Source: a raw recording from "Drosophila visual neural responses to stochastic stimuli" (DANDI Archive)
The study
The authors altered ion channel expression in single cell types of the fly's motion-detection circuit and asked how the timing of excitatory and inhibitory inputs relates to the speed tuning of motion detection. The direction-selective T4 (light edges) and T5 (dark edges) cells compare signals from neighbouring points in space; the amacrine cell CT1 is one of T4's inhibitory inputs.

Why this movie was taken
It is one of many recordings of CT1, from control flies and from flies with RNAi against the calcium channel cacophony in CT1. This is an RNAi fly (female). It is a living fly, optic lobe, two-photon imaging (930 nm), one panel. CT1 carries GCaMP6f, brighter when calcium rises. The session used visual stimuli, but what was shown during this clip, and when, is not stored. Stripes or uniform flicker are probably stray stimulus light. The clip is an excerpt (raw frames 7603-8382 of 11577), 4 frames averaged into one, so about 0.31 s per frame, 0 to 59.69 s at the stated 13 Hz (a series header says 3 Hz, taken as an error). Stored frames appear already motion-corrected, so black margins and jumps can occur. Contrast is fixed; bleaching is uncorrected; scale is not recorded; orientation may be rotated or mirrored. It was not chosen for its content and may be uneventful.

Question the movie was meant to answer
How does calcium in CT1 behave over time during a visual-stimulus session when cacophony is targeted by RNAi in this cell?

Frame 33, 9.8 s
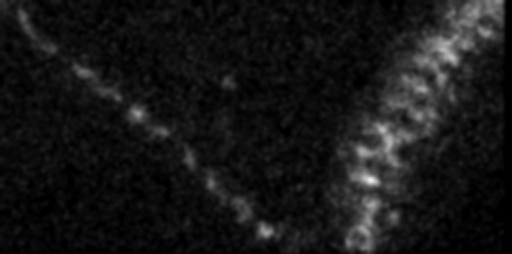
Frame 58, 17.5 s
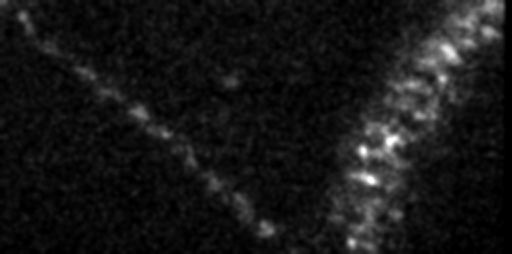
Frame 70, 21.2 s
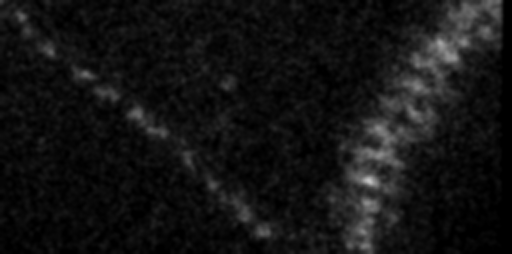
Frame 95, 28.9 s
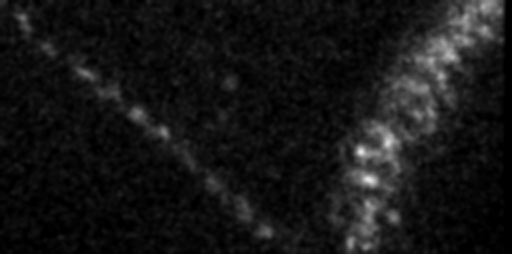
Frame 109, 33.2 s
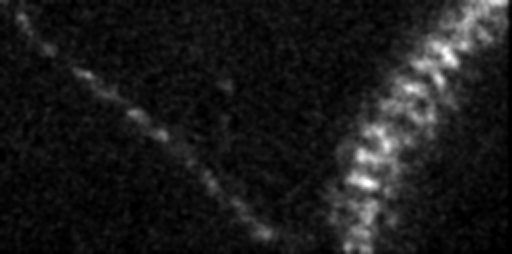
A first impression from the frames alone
Same compact CT1 sites switch off every ten seconds while membrane next to them barely changes. Seen: the sites fade near 9.8, 20, 29.8, 40 and 50 s and return near 15, 25 and 45 s, by about 1.4-1.9 times. The bar and arc beside them mostly change by a tenth or less. Known: CT1 terminals act as local units. Inference: a two-phase external stimulus probably drives calcium in hot spots that may be smaller than a terminal, or in some terminals and not their neighbours. Persistence under cacophony RNAi would then point to residual or other calcium entry. A stimulus-locked depth change is the main rival. The period holds only if 13 Hz is correct.

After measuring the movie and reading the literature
Some CT1 spots cycle; nearby spots stay flat
In one clip from one living fly, 12 of 24 bright points in one layer of a visual inhibitory cell brightened and dimmed together in three roughly ten-second cycles while 6 stayed nearly flat, yet all 24 brightened in two stronger episodes when the brain also shifted; the cause was not tested.

The tests this claim most needs cannot be run here: alignment to the stimulus, a calcium-insensitive marker, darkness, cell outlines, and control flies shown the same stimulus. What follows concerns 24 brightness peaks in one layer, one clip, one fly.

CT1 is a wide inhibitory amacrine cell with a terminal in each medulla column. The first reader saw compact sites dim every ten seconds beside nearly unchanging membrane. Scoring every peak, not only the named ones, 12 of 24 rise by more than 1.2 times in all three clean cycles, 6 of 24 stay below 1.15, and 6 lie between. No circular time shift of 60 gave more than 3 cyclers. The named spots change by 1.3-1.8 times, the bar, arc and ring by 1.02-1.12. Change maps repeat with r = 0.67-0.73.

Two corrections narrow it. The flat sites are not inert: all 24 peaks, 6 of 6 flat ones included, brighten in the two strong episodes scored. And all three strong episodes accompany a shift of the brain in the frame, so they reflect focus or movement-related calcium, unresolved.

Could the data processing have made the cycle? Averaging four raw frames and 1 px smoothing blur time by 0.3 s and space slightly; they would dilute, not create, site contrasts lasting five seconds. The counts hold without my registration (11 and 5 of 24), and regressing out residual shift changes ratios by at most 0.06. Display clipping only lowers peak ratios. A two-dimensional optical section, however, can superpose terminals and cannot record axial movement. The thin layer, 0 of 14 peaks cycling and unchanged in pattern, argues against a common focus change, not against one confined to the broad layer. The 60 s excerpt leaves three clean cycles, so strict periodicity is not established, and the layer mean has no 10 s autocorrelation peak. Seconds depend on the stated 13 Hz.

Falls at 9.8, 20.0, 29.8 and 40.0 s suggest a timed stimulus: inference. Whether cycling and flat sites share a terminal is untested; 4 of 12 cyclers have a flat peak within 12 px, but spots are no wider than thin-layer puncta, and neighbouring terminals are more likely.

None of 5 other movies shows it clearly, and site maps in two did not repeat. One relative-slope test gave only 0.10 in this movie. Nothing follows about cacophony.

The nearest paper opened, PMC8371135, reports spatially confined CT1 responses in the lobula. The source paper and Meier and Borst 2019 could not be read and may contain this. What might be new is site-scale heterogeneity in the medulla layer, pending the tests above.

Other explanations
1. Neighbouring terminals with different receptive fields, or terminals superposed in depth: about 0.55 as the reason for the site contrast. For: EM shows a CT1 terminal in each medulla column, regularly tiled; CT1 responses in Lo1 are confined to about 5 degrees. Against: nothing decisive.
2. Sub-terminal hot spots: about 0.2. For: spots 5-7 px wide, 4 of 12 cyclers with a flat peak within 12 px. Against: thin-layer puncta have the same width (5.6-7.5 px), so the blur limit may set spot size; no outlines.
3. Flat sites are unresponsive or dominated by out-of-focus signal: about 0.15. Against: 6 of 6 brighten in the two scored strong episodes, unless that rise is itself focal.
4. Stimulus-locked depth change: about 0.1. Against: thin layer unchanged, margins and shift regression without effect. Not excluded: a tilt or axial movement affecting only the broad layer; the thin layer may be less depth-sensitive.
5. Stray light or laser fluctuation: below 0.03; background flat, thin layer 0 of 14.
Strong episodes: focus change against movement-related calcium rise is unresolved. Bars stay high to about 37 s after the horizontal shift has reversed, and are back at baseline at 55-60 s while a bottom shift persists; this leans towards calcium.

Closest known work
Nearest opened: PMC8371135 (passages): GCaMP6f in CT1 terminals of lobula layer 1, spatially confined OFF-bar responses of about 5 degrees, said to fit strong compartmentalization. Same: local CT1 calcium. Differs: lobula, no RNAi. Left as new, if real: adjoining M10 sites with different slow cycles, plus a layer-wide movement-linked rise.
Meier and Borst 2019, 'Extreme compartmentalization in a Drosophila amacrine cell' (not opened; no PMC id found; known here only as reference 36 of PMC8371135): probably the closest work, and could already contain this.
PMC5435463 (opened, a check, passages): EM, one CT1 terminal per medulla column in M10, inputs from Mi1, Mi9 and T4; the passages show no activity.
PMC7655108 (opened, a check, passages): CT1 as a GABAergic input to T4/T5; cacophony as presynaptic calcium entry; no CT1 calcium imaging in the passages.
PMC13211874 (opened, a check, passages): CT1 in passing.
PMC10616905 (listing only): bouton-to-bouton calcium heterogeneity in the mushroom body. PMC7541083 (listing only): localized activity in APL.

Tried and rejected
Antiphase sites: 0.3% of pixels. Whole-layer 10 s periodicity: no autocorrelation peak. Thin-layer cycle: 0 of 14 peaks, though its mean rises 1.3-1.4x from the low state in strong episodes. Strong episodes as a second stimulus: dropped after finding displacement. Movement-linked brightening elsewhere: |r| with margins at most 0.22 in the 5 other movies. Relative-slope heterogeneity: r 0.68-0.79 in the others but 0.10 here, a result against stable site differences in response to the layer mean; the 5 s blocks separate cycle phases and motion inflates the other values, so it was not relied on. With other blocks it was 0.67 here. Site maps in 15983023 and 15982663: not repeatable.

